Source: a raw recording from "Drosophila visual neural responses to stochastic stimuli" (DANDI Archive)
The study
The authors imaged neurons of the motion-detection circuit in the optic lobe of living fruit flies during visual stimulation, and altered ion channel expression in single cell types to ask how input timing relates to the speed tuning of motion detection. Tm3 is one of the excitatory inputs to the direction-selective T4 cells.

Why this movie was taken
It is one of many recordings of Tm3 axons, from flies with RNAi against the calcium channel cacophony in Tm3 (this one, a female) and from control flies. It was not chosen for what it shows and may be uneventful. One grey panel shows two-photon fluorescence (930 nm excitation) of GCaMP6f, brighter when calcium rises. The clip has 195 frames, about 0.31 s apart, from 0 to 59.69 s, cut from the middle of a longer session; each frame averages 4 raw frames (stated rate 13 Hz; the series header disagrees), so faster changes are blurred. Frames appear already motion-corrected, are lightly smoothed and enlarged 2x, with one fixed contrast. Bleaching is uncorrected. Scale, orientation and stimulus times are not recorded; horizontal stripes or uniform flicker are probably stray stimulus light.

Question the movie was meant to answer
How does calcium in Tm3 axons vary over time during a visual-stimulus session when cacophony is targeted by RNAi in these cells?

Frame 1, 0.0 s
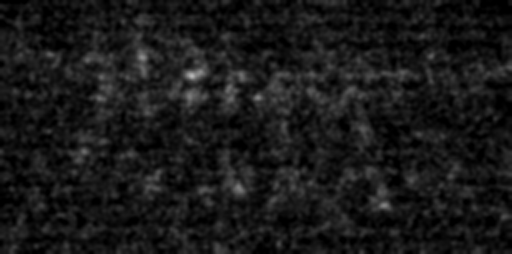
Tm3 neurons are columnar cells of the fly optic lobe, repeated across the medulla so that each samples a small patch of visual space. From other work, L1 hyperpolarizes when light increases and releases less inhibitory glutamate, which helps depolarize Tm3, with GABA-dependent inhibition elsewhere in the circuit also shaping the response (PMC6845231). The depolarization opens voltage-gated calcium channels, and Tm3 then releases acetylcholine onto T4 dendrites in medulla layer 10, before its axon continues to the lobula. Cacophony is the main presynaptic calcium channel (Cav2 type) at fly synapses, so knocking it down in Tm3 should weaken or reshape calcium entry at release sites, and perhaps the timing of the excitation reaching T4. Remaining channel protein or other channel types could still carry calcium.

In this frame Tm3 reports low calcium overall, with GCaMP6f barely above noise. The signal gathers into small spots and short processes in two bands separated by a sparser zone, probably arbors in different layers of the neuropil, crossed by columns. Tm3 has output arbors in layers 9 and 10 but also input arbors in layers 1 and 5 (PMC6845231), so not every bright spot need be a release site. A few swellings in one band are brightest, which could mean active boutons, more indicator, or better focus. A single frame cannot separate resting calcium from a visual response, nor show an effect of the knockdown without controls.

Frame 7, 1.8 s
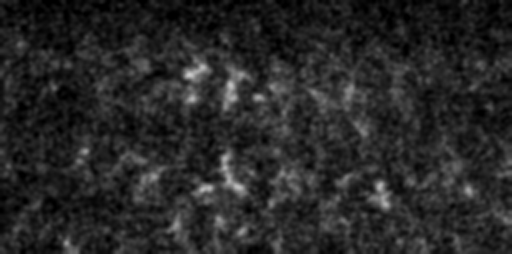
Calcium probably rises in several Tm3 terminals at the end of this interval, after more than a second of low, flickering signal. From about 1.5 s, and more clearly at 1.8 s, GCaMP6f brightens along connected processes in both bands: the paired swellings and the neighbouring upright process in one, the branched arbor and a separate terminal cluster in the other. Because whole short branches light up together, depolarization may be opening calcium channels across these arbors, either remaining cacophony or other types; the indicator cannot tell which.

The rise is not uniform. Terminals at one end of the first band, visible until about 0.9 s, are fainter by 1.8 s, while spots appear beyond the second band. Columns viewing different patches of space could respond differently, but a small focus shift would also swap structures this way. Stray light alone would not sharpen individual branches. Without stimulus times, a light-evoked response remains a guess.

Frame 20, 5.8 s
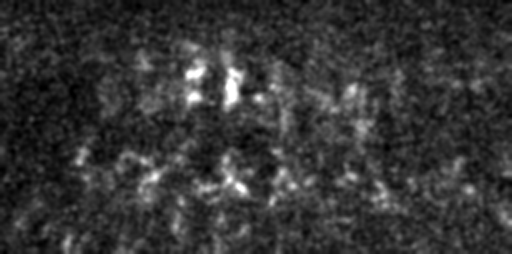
Calcium climbs further in the Tm3 terminals of the first band, in two steps. GCaMP6f brightens in the upright process and paired swellings by 2.5 s, falls back by 3.7 s, then recovers by 4.3 s and is strongest at 5.8 s. This supports the earlier reading of a real rise. Neurites in the second band join the dip and recovery. A drop shared by many columns suggests a common drive, such as a full-field change in light, with calcium pumped out between bouts of channel opening. Stray light contributes a little, since the tissue-poor margin is darker at 3.7 s too, even darker than before the rise, but the upright process loses several times more than the margin does.

The terminals do not keep equal pace. The first-band swellings gain most, while the stalk of the branched arbor and the separate cluster are hardly stronger at 5.8 s than they already were at 1.8 s. Calcium entry may differ between layers or columns, but slow drift in depth could do the same. Clearly, cacophony RNAi has not left these terminals with a flat signal, though how much it reduces calcium entry cannot be judged here.

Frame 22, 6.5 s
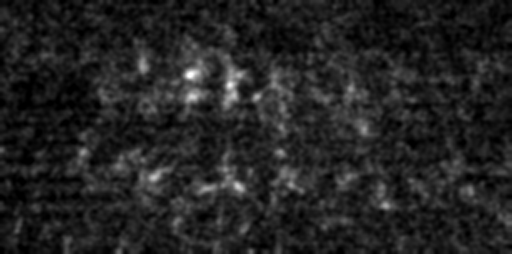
Calcium probably falls across Tm3 terminals in both bands, abruptly, within about one frame. GCaMP6f stays high at 6.2 s, when a slanted neurite toward one end of the second band even brightens, then drops almost everywhere by 6.5 s. The upright process, the branched arbor and the second-band cluster each lose about a third or more of their signal, while the paired swellings dim less, the upper one least. These arbors keep their shape and place, so a large focus shift is unlikely.

The drop resembles the dip at 3.7 s, again with a darker background, and faint stripes now cross the field. Less stray stimulus light could therefore account for a small part of the dimming, although the upright process loses far more than its surroundings do. If the screen did darken, L1 would depolarize and release more inhibitory glutamate onto Tm3, closing calcium channels while pumps and buffers clear the calcium. GCaMP6f can fall substantially within a few hundred milliseconds, so this speed is plausible, but the cause remains a guess.

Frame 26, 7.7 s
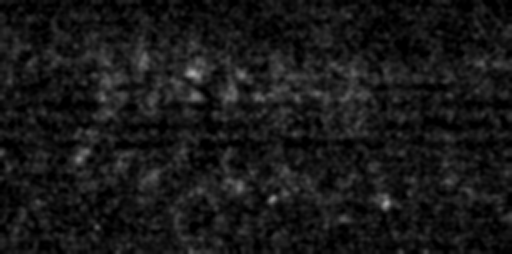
Calcium probably keeps falling in most of the imaged Tm3 terminals, so the drop noted at 6.5 s was only the start of a longer decline. GCaMP6f weakens modestly by 6.8 s, then clearly by 7.1 s in the upright process and branched arbor, and the signal stays low through 7.7 s. A fall lasting most of a second fits reduced channel opening while pumps clear calcium, with the indicator's own decay adding some lag. Sustained inhibition from L1 could cause this, but stimulus timing is unknown.

The loss is uneven. The brighter paired swelling dims but remains distinct, while the separate second-band cluster and a spot between the bands at one end hold their signal. Those sites may have more indicator, higher resting calcium or a different visual input. Faint processes near that end also become easier to see by 7.1 s, so a slight depth change may contribute. Dark stripes at 7.7 s make local dimming there unreliable.

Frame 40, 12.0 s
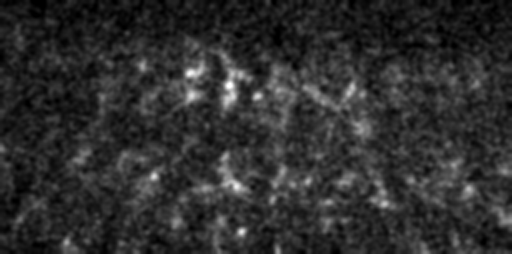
Calcium probably stays low in most Tm3 terminals for about four seconds, then surges across both bands between 11.4 and 12.0 s. GCaMP6f flickers weakly until then, and at 12.0 s the upright process, paired swellings and branched arbor brighten strongly and together. Shared excitation, perhaps L1 releasing less glutamate as light increases, could depolarize many columns at once and open their remaining calcium channels. The raised background may include stray light or out-of-focus fluorescence, but the upright process gains far more than its surroundings.

A V-shaped pair of neurites and spots beyond the second band also emerge, while terminals at the opposite end of the first band, visible from 9.8 to 11.4 s, fade. The same swap accompanied the rise near 1.8 s. Its return could reflect a repeated stimulus, but also brain movement in depth, so I was too quick to call a focus shift unlikely at 6.5 s. Real calcium entry and a changed plane may both contribute.

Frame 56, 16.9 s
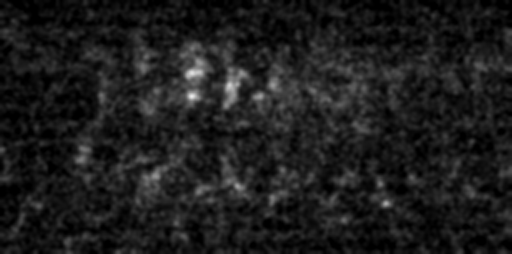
Tm3 terminals hold calcium high for about four seconds, then probably lose much of it between 16.0 and 16.9 s. GCaMP6f stays bright in the upright process and paired swellings through 16.0 s, so channel opening probably continues to offset calcium removal. At 13.5 s these terminals remain bright although the background darkens, so stray light alone cannot explain the plateau. In that same frame the spots beyond the second band sink almost to their quiet level and the V-shaped neurites and the stalk of the branched arbor weaken; all recover by 14.2 s. Processes in different layers or columns may be briefly receiving different drive, though a small depth change would look similar.

By 16.9 s the upright process and branched arbor dim strongly while the paired swellings hold better, much as at 6.5 s. The falls are about 10 s apart, as are the rises near 1.8 and 12.0 s. This could reflect light alternating roughly every 5 s, with L1 inhibiting Tm3 in the dark phase. Returning stripes and a darker background mean a small part of the drop may be optical.

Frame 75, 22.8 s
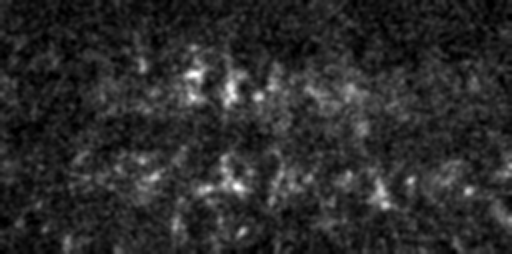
Tm3 terminals complete another low phase, then refill with calcium between 20.9 and 21.8 s. GCaMP6f is weak in both bands from 17.8 to 20.9 s, even in the paired swellings, although the upper one remains the most visible, so their better hold at 16.9 s was mostly a delay rather than a lasting exception. The upright process and branched arbor then recover strongly by 21.8 s, and the swellings reach similar brightness only by 22.8 s, after a shallow shared dip at 22.5 s, perhaps because calcium entry or clearance differs among terminals.

This third rise comes about 10 s after the last, strengthening the case for a regularly repeated stimulus. Light increments that release Tm3 from L1 inhibition could reopen its remaining calcium channels each time. The tissue-poor margin is slightly darker at 21.5 and 21.8 s than in the low phase, and brightens only later, so added stray light cannot explain the start of the rise.

Spots beyond the second band return while terminals at one end of the first band fade, as before. Different responses among terminals or recurring depth movement could produce this swap.

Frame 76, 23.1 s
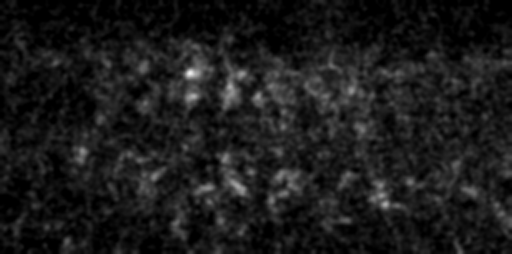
Tm3 terminals in both bands probably lose calcium signal within a single frame, but only about a second and a half after the last rise, so this may be a brief dip rather than the end of the high phase. GCaMP6f falls by about a third in the upright process, the round terminal beside it and the brightest tip of the branched arbor, while the upper of the paired swellings loses less and stays bright. Calcium entry or clearance may differ among these terminals.

The tissue-poor margin darkens too, to below its level in the quiet phases, so the screen has probably become darker for a moment. Less stray light explains a small part of the loss, but the upright process loses about three times as much as the margin. Renewed L1 inhibition could briefly reduce channel opening, as may have happened in the similar dip at 3.7 s, when the margin also fell below its quiet level. The spots beyond the second band fade as well, while the arbors stay in place, so a slight depth change is possible but not needed.

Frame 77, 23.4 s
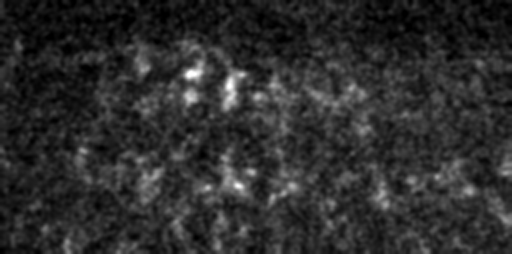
Tm3 terminals regain their high calcium signal within one frame, so the loss at 23.1 s was a brief dip and the high phase continues. GCaMP6f brightens strongly along the whole upright process and in both paired swellings, and the tip of the branched arbor sharpens into a bright spot. Sustained excitation is probably still opening calcium channels in these axons.

The recovery is shared by both bands: the looped arbor, the clusters along the second band and the spots beyond it all brighten again, though some arbors look slightly different in outline. A rebound across so many columns points to a common visual drive rather than independent events in single terminals. The tissue-poor margin brightens again too, so stray light contributes, though far less than the upright process gains. A momentary darkening that renewed L1 inhibition, followed by more light, would fit both steps; with each frame averaging about 0.3 s, a fast dip and recovery of calcium is plausible, but a momentary depth shift is not excluded.

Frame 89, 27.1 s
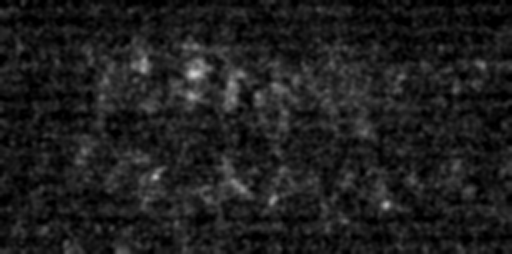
Tm3 terminals hold calcium high for another three seconds, then lose much of it between 26.5 and 27.1 s. GCaMP6f varies in the upright process but stays strong there and in the paired swellings through 26.5 s, while the background darkens and brightens in patches. At 27.1 s the upright process and branched arbor dim sharply but keep their outlines, so calcium removal probably now exceeds entry. The upper swelling and two second-band spots hold better. Stripes and a darker field again add an optical component.

This third fall comes about 10 s after the last, reinforcing a repeating stimulus with roughly 5 s active phases. In other work, Tm3 responses to light steps are fairly transient, so my earlier simple light-dark alternation explains these plateaus poorly. Continually fluctuating light, alternating with a steady screen, could instead depolarize Tm3 repeatedly, with slow indicator decay blending the calcium pulses. The shifting background fits this, but remains indirect evidence.

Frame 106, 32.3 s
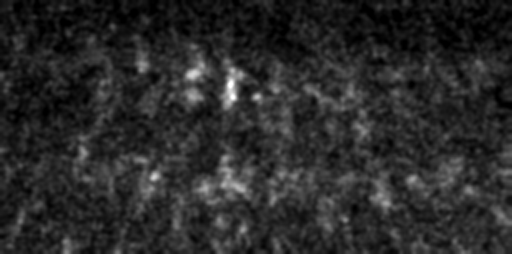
Tm3 terminals sit through another low-calcium phase of about four to five seconds, then refill between 31.4 and 32.3 s. GCaMP6f stays weak from 28.0 to 31.4 s, though the upper paired swelling and one second-band spot remain visible, perhaps because they hold more indicator or resting calcium. By 32.3 s the upright process gains most, and the paired swellings and branched arbor brighten with it, so channel opening probably again outpaces calcium removal in many columns at once.

This is the fourth rise at roughly 10 s spacing, after those near 1.8, 12.0 and 21.8 s, which strongly favours a repeating stimulus over spontaneous activity. The haze among the arbors also rises while the tissue-poor margin stays dark, so much of it probably comes from out-of-focus Tm3 processes rather than stray light. Spots beyond the second band reappear, leaving some depth movement possible. The upright process still responds strongly, with no obvious rundown, but the knockdown's effect cannot be judged without controls.

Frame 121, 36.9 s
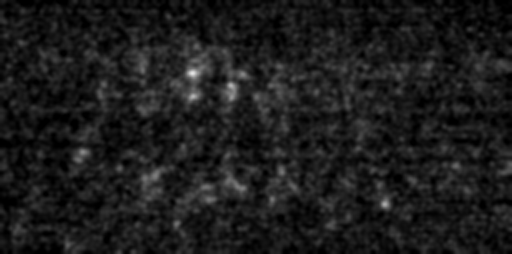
Tm3 terminals stay loaded with calcium for about four seconds, then lose most of that signal between 36.3 and 36.9 s. This fourth fall again comes about 10 s after the last, so the active phase has kept much the same length. As at 22.8 s, the upper paired swelling brightens after the upright process, reaching full strength by 32.9 to 33.2 s; calcium entry or clearance may differ between these terminals.

The plateau is uneven. First-band terminals beside the paired swellings build up more slowly and peak at 34.2 s, about two seconds after the upright process has risen. At 34.5 s the upright process, branched arbor and spots beyond the second band weaken sharply, while the swellings and those late terminals lose little; by 35.4 s the weakened arbors have recovered and the late terminals are still raised. Fluctuating light reaching columns differently could do this, but a brief depth shift would also change terminals unequally.

By 36.9 s the upright process has shrunk to a faint remnant, while the swellings and isolated spots in the second band persist. Calcium removal probably now exceeds entry, although the returning stripes and darker field mean less stray light exaggerates the drop slightly.

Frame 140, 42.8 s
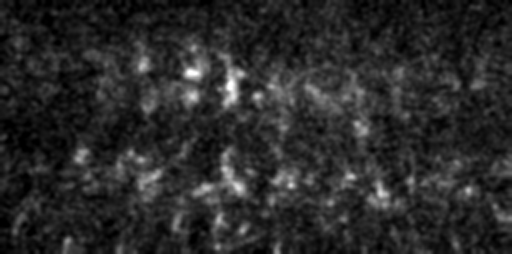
Tm3 terminals pass through a fifth low-calcium phase of about four seconds and then refill, with the rise under way by 41.8 s and much stronger at 42.8 s. GCaMP6f in the branched arbor and upright process falls nearly to the haze between 37.8 and 40.9 s, while the upper paired swelling stays faintly visible, again suggesting more indicator or resting calcium there. The roughly 10 s rhythm persists, so a repeating stimulus probably still drives channel opening across many columns.

At 41.8 s the swellings and arbors brighten while part of the neighbouring background goes darker, which supports calcium entry over added stray light. The upper swelling is already bright then, before the upright process reaches full strength, so the swelling's later rise noted at 22.8 and 36.9 s is not a fixed property of that terminal. Short processes beyond the second band reappear by 42.8 s; they may be responding too, or entering focus. The upright process still responds strongly, without obvious rundown.

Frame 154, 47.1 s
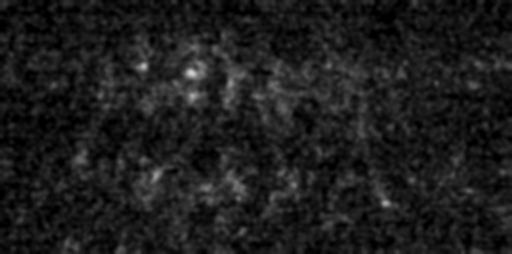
Tm3 terminals keep calcium high for a fifth active phase, then probably lose much of it in two stages. GCaMP6f in the upright process is already weaker by 46.5 s, then drops sharply there, in the small round terminal beside it and in the branched arbor by 47.1 s. Channel opening has probably declined, letting pumps and buffers lower calcium. This fall again comes about 10 s after the last, although stripes and a darker field exaggerate it slightly.

The plateau swings widely. Both bands dim at 44.3 s, surge at 44.6 s to among the brightest levels so far, then at 45.8 s lose much of that signal within one frame: the upright process falls by about 40 percent and the paired swellings and branched arbor with it, before partly recovering at 46.2 s. So many columns moving together suggests a fluctuating common drive, with channel opening failing for a moment to keep up with calcium removal. The background brightens with the surge and darkens with the dip, but by far less than the main terminals change, so stray light is a minor part. Processes beyond the second band mostly persist until 46.5 s, then fade with the main terminals, which makes a calcium response there more plausible.

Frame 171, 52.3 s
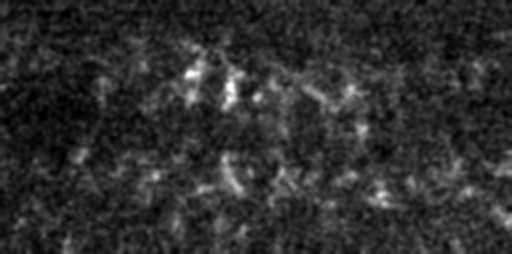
Tm3 terminals go through another low-calcium phase of about four seconds, then take up calcium again in both bands between 51.7 and 52.3 s. This sixth rise keeps the roughly 10 s rhythm, so a repeating stimulus probably still depolarizes many columns together and opens whatever calcium channels the RNAi has left. GCaMP6f in the upright process sinks almost into the haze by 50.5 s, then becomes as bright as the upper swelling at 52.3 s. That swelling and one second-band spot stay visible throughout the low phase, again suggesting more indicator or higher resting calcium there.

The stalk of the branched arbor also returns as a sharp curved process. At 52.0 s the upright process has already doubled while the tissue-poor margin is slightly darker than in the low phase, so stray light cannot account for the start of the rise; the margin brightens clearly only at 52.3 s. The slanted neurites and processes beyond the second band reappear too, while a first-band terminal beside the swellings does not brighten yet. It lagged the upright process in most earlier rises, by up to about a second and a half, so its calcium may build up more slowly or its column may be driven later.

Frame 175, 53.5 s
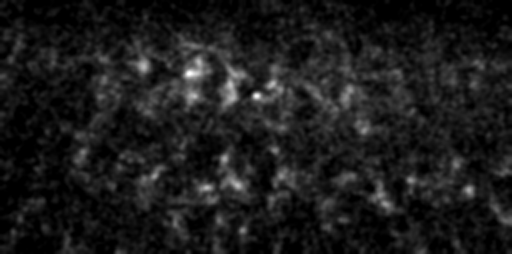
Calcium keeps building in the first-band Tm3 terminals until about 52.9 to 53.2 s, then probably dips within one frame by 53.5 s. GCaMP6f first strengthens in both paired swellings, the small round terminal beside the upright process and the first-band terminal next to the swellings. The last of these was dark at 52.3 s, so it joins this rise late, as before. Continued channel opening with different entry or clearance rates could explain the staggered build-up.

At 53.5 s the swellings, upright process and round terminal each lose roughly a quarter to more than a third of their signal, and the lagging terminal dims too; the round terminal starts so bright that its centre still stands out. The tissue-poor margin darkens below its quiet-phase level, as it did in the dips at 3.7, 23.1 and 43.1 s, so the screen was probably darker for a moment and L1 inhibition may have returned briefly. The light otherwise follows a different course in each cycle, which favours irregular fluctuation over one fixed dark step. The upright process's changed outline hints at a small depth shift. The active phase is probably not over, since earlier ones lasted 4 to 5 s.

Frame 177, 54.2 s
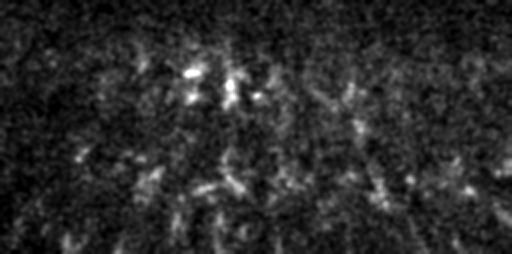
Tm3 terminals in the first band regain a high calcium signal within about 0.6 s, so the fall at 53.5 s was a brief dip inside the sixth active phase, much like the one at 23.1 s. GCaMP6f recovers first in the upper swelling and along the upright process at 53.8 s, then strengthens further in both, and in the lower swelling, by 54.2 s. Calcium entry probably outpaces removal again, perhaps as fluctuating light renews Tm3 depolarization.

The tissue-poor margin brightens too, but far less than these terminals, so stray light explains only part of the recovery. Movement may matter as well: an oblique process arching over the upright one disappears by 53.8 s, while the upright process returns to its straight outline and short neurites beyond the second band sharpen. The first-band terminal beside the swellings, which fell with the others at 53.5 s, does not share the recovery, so its late brightening near 53 s did not last, and differing responses or a depth shift remain possible.

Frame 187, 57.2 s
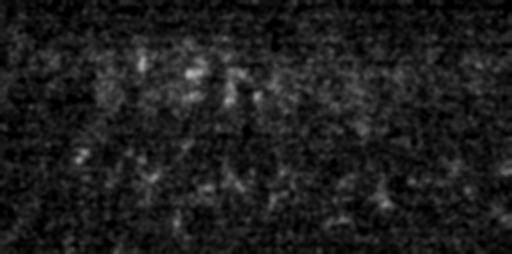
Tm3 terminals probably go through two more calcium dips and recoveries before the sixth active phase ends between 56.6 and 57.2 s, again about 10 s after the last fall. GCaMP6f in the upright process and paired swellings drops by 54.8 s, surges by 55.7 s, weakens at 56.0 to 56.3 s, then rebounds within one frame. The tissue-poor margin falls below its quiet-phase level at 54.8 and 56.0 s, so fluctuating light could cause these dips by repeatedly depolarizing and releasing Tm3, with pumps clearing calcium between bouts. Several dips in one phase also fit irregular fluctuation better than a single dark step.

The peaks differ: the small round terminal is bright at 55.7 s but weak at 56.6 s, when the upright process is strongest. Columns viewing different light could explain this, as could small depth shifts.

By 57.2 s the upright process and branched arbor are faint, while a first-band terminal beside the swellings and one second-band spot hold their signal. Returning stripes and a darker field again exaggerate the loss slightly.

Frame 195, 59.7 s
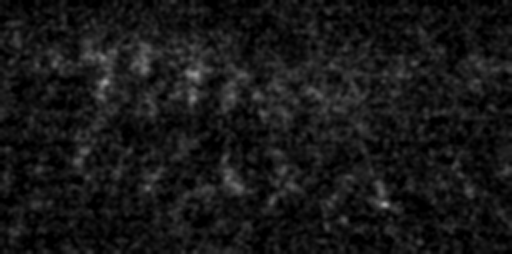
Tm3 terminals settle into a sixth low-calcium phase, with channel opening probably reduced and pumps bringing calcium back toward rest. GCaMP6f in the upright process and small round terminal fades gradually to near the haze by 59.4 s, a slower tail than the abrupt drop before it. The upper swelling flickers, briefly brightening at 58.5 s, and it and one second-band spot remain visible, again fitting more indicator or higher resting calcium there.

First-band terminals at one end become clearer at 59.7 s. In each of the five earlier low phases bounded by a rise, the outermost of them brightened by very roughly a quarter over about 4 s, then dropped back as their neighbours rose. These cells could be inhibited by the stimulus and recover slowly, opposite to their neighbours, but slow stimulus-locked movement in depth remains possible.

The clip ends before the next rise, expected near 62 s. Across the minute, six active phases recur about every 10 s without obvious rundown, so Tm3 axons targeted by cacophony RNAi still show repeated calcium signals. Whether these are smaller or slower than normal needs matched control flies.

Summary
Tm3 neurons carry light-increment signals to T4 motion detectors. From other work, L1 releases less inhibitory glutamate when light increases, Tm3 depolarizes, with GABA-dependent inhibition also shaping the response (PMC6845231), calcium channels open in its terminals, and acetylcholine is released. GCaMP6f reports the calcium part of this chain, slowed by the indicator.

Here, Tm3 processes in two bands, probably two neuropil layers, alternated between low and high calcium about every 10 s. Rises came near 1.8, 12, 22, 32, 42 and 52 s; falls came near 6.6, 16.9, 27, 36.7, 47 and 57 s. Each active phase lasted about 4.5 to 5 s and was uneven, with brief shared dips such as those at 23.1, 45.8 and 53.5 s. The upright process, paired swellings and branched arbor took part repeatedly. A repeating visual stimulus is the likeliest drive, with channel opening outpacing calcium removal in each active phase. Stray light in the tissue-poor margin fluctuated during active phases and was steady between them, which suggests flickering light alternating with a constant screen.

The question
The movie answers the question partly. Calcium in these cacophony-RNAi Tm3 axons is not flat: six active phases recur with similar strength and no obvious rundown. The high signal at 12.0 s against the low signal at 0.0 and 59.7 s shows the range, and 27.1 and 47.1 s show terminals part-way through a fall. On average the upright process gains about sixteen times as much as the tissue-poor margin, and the rises near 22 and 52 s began while the margin was slightly darker than at rest, so stray light cannot explain them. No sideways shift accompanies the cycle, although depth movement is not excluded. After each fall only about a tenth of the signal is left within roughly a second, a decay that includes the indicator's own.

A control clip from the same dataset alternates at the same roughly 10 s spacing, with a similarly quick fall, so the rhythm probably comes from the stimulus rather than the knockdown. Another control clip and another knockdown clip lack such clean cycles. Single clips with different brightness scales cannot show whether RNAi makes the signals smaller or slower; that needs matched stimulus times, many flies and a measure of knockdown.

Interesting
First, Tm3 terminals stay active for 4.5 to 5 s, with dips inside each phase that often coincide with a darker margin. In other work Tm3 responses to light steps are transient (PMC6845231), so fluctuating light could repeatedly depolarize them, with indicator decay blending the pulses. I am sure of the plateaus, less of the cause. Aligning unaveraged traces to the stimulus, and comparing single light steps, would test this.

Second, the upper swelling and one second-band spot remain visible when the upright process fades (27.1, 47.1 s). They may hold more indicator or resting calcium. The difference is clear, its origin uncertain. Co-expressing a calcium-insensitive red marker, or using lifetime imaging, would separate these.

Third, the outermost first-band terminals at one end behave differently from their neighbours: their signal climbs slowly through each low phase and drops back at the next rise (clearer at 59.7 s, faint at 12.0 s). The pattern repeated at all five later rises. Columns with different receptive fields could be inhibited by the stimulus and recover, but slow stimulus-locked depth movement could look the same. Fast volumetric imaging with a structural marker, plus receptive-field mapping, would decide.

